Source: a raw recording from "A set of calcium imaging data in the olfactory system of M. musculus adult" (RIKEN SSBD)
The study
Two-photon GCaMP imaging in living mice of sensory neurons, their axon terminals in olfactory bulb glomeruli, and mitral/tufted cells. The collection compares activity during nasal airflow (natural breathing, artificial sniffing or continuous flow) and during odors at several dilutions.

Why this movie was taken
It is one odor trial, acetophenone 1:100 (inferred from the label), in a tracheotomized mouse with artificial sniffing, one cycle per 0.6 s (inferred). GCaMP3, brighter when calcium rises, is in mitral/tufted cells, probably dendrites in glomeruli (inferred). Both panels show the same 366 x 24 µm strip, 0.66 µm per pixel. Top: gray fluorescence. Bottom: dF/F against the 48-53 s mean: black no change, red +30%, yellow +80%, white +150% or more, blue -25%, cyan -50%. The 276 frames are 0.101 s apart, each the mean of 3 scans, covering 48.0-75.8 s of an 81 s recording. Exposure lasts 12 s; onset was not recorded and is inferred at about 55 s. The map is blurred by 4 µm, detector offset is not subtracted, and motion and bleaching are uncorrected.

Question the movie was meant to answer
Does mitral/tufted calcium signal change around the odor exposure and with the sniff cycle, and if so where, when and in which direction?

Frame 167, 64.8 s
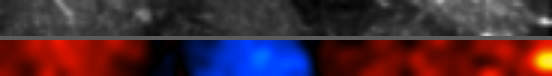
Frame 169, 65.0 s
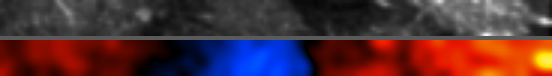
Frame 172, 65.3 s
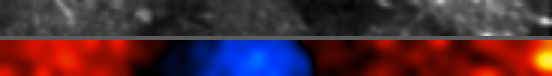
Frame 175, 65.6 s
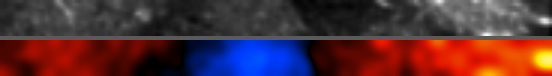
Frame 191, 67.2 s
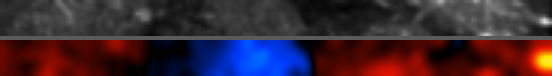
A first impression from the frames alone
Gap processes stay active, out of step, after both adjoining tufts have fallen below their means. Frames: at 67.8 s the lower gap is raised by about 20-25% while the far tuft is about 12% low and the central tuft 25-30% low, with a sharp oblique border against the far tuft. The elevation is still visible at 68.6 s and nearly gone by 69.4 s. During the odor the same processes are low when the far tuft peaks (66.2 s) and higher when it falls (67.2 s). Inference: this may be a separate, dim or deeper glomerulus driven at another sniff phase and with slower decay, or an odor-offset response or release from lateral inhibition. The late signal is among the stronger signals in this region, so a simple spill of light from the tufts cannot explain it.

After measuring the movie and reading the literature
Dim neighbouring processes brighten just as odor ends
In a living mouse's smell centre, a dim patch of nerve-cell processes followed each sniff out of step with its bright neighbour, and in all four odor trials checked (one field of view) it brightened again for about two seconds as the neighbour went dim at the end of the odor; the cause was not tested.

What could not be tested comes first. There is no blank trial, odor or airflow trace, dilution series or z-stack, so the cause remains open. The claim covers one region, four trials and one odor dose, probably in one mouse.

Within those limits the observation holds and is stronger than first described. During steady odor the lower gap sits about a third above baseline, the far tuft is raised and strongly sniff-modulated, and the central tuft is suppressed. After the far tuft's last peak its signal falls below baseline within about 0.5-0.7 s. Meanwhile the gap core climbs from 0.37 to 0.77 at +1.0 s and returns to baseline at about +2.5 s. Its 0.6-s average rises from 0.37-0.42 (s.d. about 0.04) to 0.66-0.72 in 4 of 4 trials.

The core is 108-115° from the far tuft in the sniff cycle in 4 of 4 trials. It keeps that phase, within 22°, after the far tuft has shut off. This modulation exceeds what a smooth bump with noise gives in 4 of 4 trials, with a secondary peak at +1.5 to +1.7 s. So the late signal is still timed to sniffs, which favours continued drive over one free rebound.

Two measurements limit the interpretation. The core was just as high early in the odor (0.67-0.73), so the late event is a return to that level. The far tuft was raised (0.44-0.53) at that early peak, which counts against it as the sole inhibitor.

Processing is unlikely to have made the effect. The movie averages three scans per frame, far shorter than the two-second event. The separately scaled map agrees. The 4 µm blur affects only the map, and the gray panel shows the rise in 88-94% of lower-gap pixels. The unknown offset changes size, not direction. Spill would lower the gap, and subtracting it enlarges the rise. The gap edge on the same rows does not rise. Texture contrast shows no defocus, though texture correlation dips slightly late, so a small focus change is not excluded. The strip is an excerpt, so a parent glomerulus outside it would be missed.

The likeliest account, inferred, is a separate dim M/T compartment receiving residual odor while concentration-dependent inhibition or adaptation eases (related: PMC11908152). A valve-linked airflow change remains possible.

The nearest opened paper, PMC4219419, reports occasional mitral off-responses and none in external tufted cells. What is left as new is the sniff phase kept by one compartment while its neighbour shuts off. The source paper was not found. A blank valve trial, a dilution series and a z-stack would decide.

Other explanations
1. Slow decay without a rise (about 0.03): level rises above steady in 4 of 4 trials. The tail after +1.7 s could still be calcium or GCaMP3 decay.

2. A response no longer cut short by the next sniff's inhibition, or intrinsic rebound (about 0.2). For: the rise starts at the usual sniff phase and then fails to dip. Against a single rebound: secondary peak in 4 of 4. Not separable here.

3. Release from inhibition specifically by the far tuft (about 0.12). For: opposite change at the same moment in 4 of 4. Against: the early core peak occurred with the far tuft raised in 4 of 4. The central tuft is unlikely to be the releaser: it was below baseline by about 60 s and did not change at 67 s.

4. Airflow or pressure change at valve closing (about 0.15). No blank trial; cannot be tested.

5. Light spill from the tufts (under 0.03): both are below baseline; subtracting 2-10% of the far signal enlarges the rise.

6. Detector crosstalk on the same lines (about 0.03): same-row gap edge changes by 0 to -0.8 counts while the core gains 5.0-6.2; phase is not 180°.

7. Motion or focus (about 0.05): lateral shift 0.3 px or less on that side. Fine-texture contrast in the gap is 0.152-0.157 late against 0.149 steady and 0.152-0.160 afterwards, so no defocus is seen. Against: gap texture correlation with the post-odor image dips late (0.68-0.84; steady 0.77-0.89), which new activity or a small focus change could give.

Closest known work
Nearest: PMC4219419 (opened at passages). Mitral cells occasionally show off-responses (citing Davison & Katz 2007, Kato 2012); none were detected in almost 1000 external tufted cell-odor pairs. Same: M/T calcium rise at odor end in mouse bulb. Differs: cell bodies, and no sniff-by-sniff phase in the passages read. Left as new: one M/T compartment whose post-odor rise keeps its own sniff phase while its neighbour shuts off.

PMC3578271 (opened at passages): OFF responses of juxtaglomerular neurons follow stimulus duration. Differs: a different, juxtaglomerular population and cell bodies.

PMC11908152 (opened at passages): M/T glomeruli often respond non-monotonically to concentration, explained by intra- and interglomerular inhibition. Same: a mechanism that could give a larger response as odor thins. Differs: no offset peak in passages read.

PMC8059884 (opened at passages): glutamate onto M/T dendrites can return slowly after odor. Differs: slow return, not a rise.

PMC3610170 (opened at passages): apparent M/T offset responses in awake mice from sniff bursts. Differs: sniffing here is artificial (inferred).

PMC8578712 (opened at passages): suppression in M/T apical tufts, eliminated by APV+NBQX.

PMC7073388, PMC8127944, PMC4672005 (opened at passages): nothing matching found.

PMC6367436 (abstract only, not opened): lateral inhibition from a handful of glomeruli.

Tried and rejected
Spill from tufts: correction enlarges the rise. Same-line crosstalk: unlikely. Lateral motion: 0.3 px or less on that side. Defocus: no loss of texture, though texture correlation dips. Slow decay: level rises in 4/4. Exact antiphase: rejected, about 110°. Quadratic-fit leakage as the source of post-odor sniff modulation: rejected, exceeds the smooth-bump null at orders 2-5 in 4/4. Display scaling: same result from the dF/F map. Saturation: about 0.05% of gray pixels. An unlisted trial, FOV1_9, could not be opened.

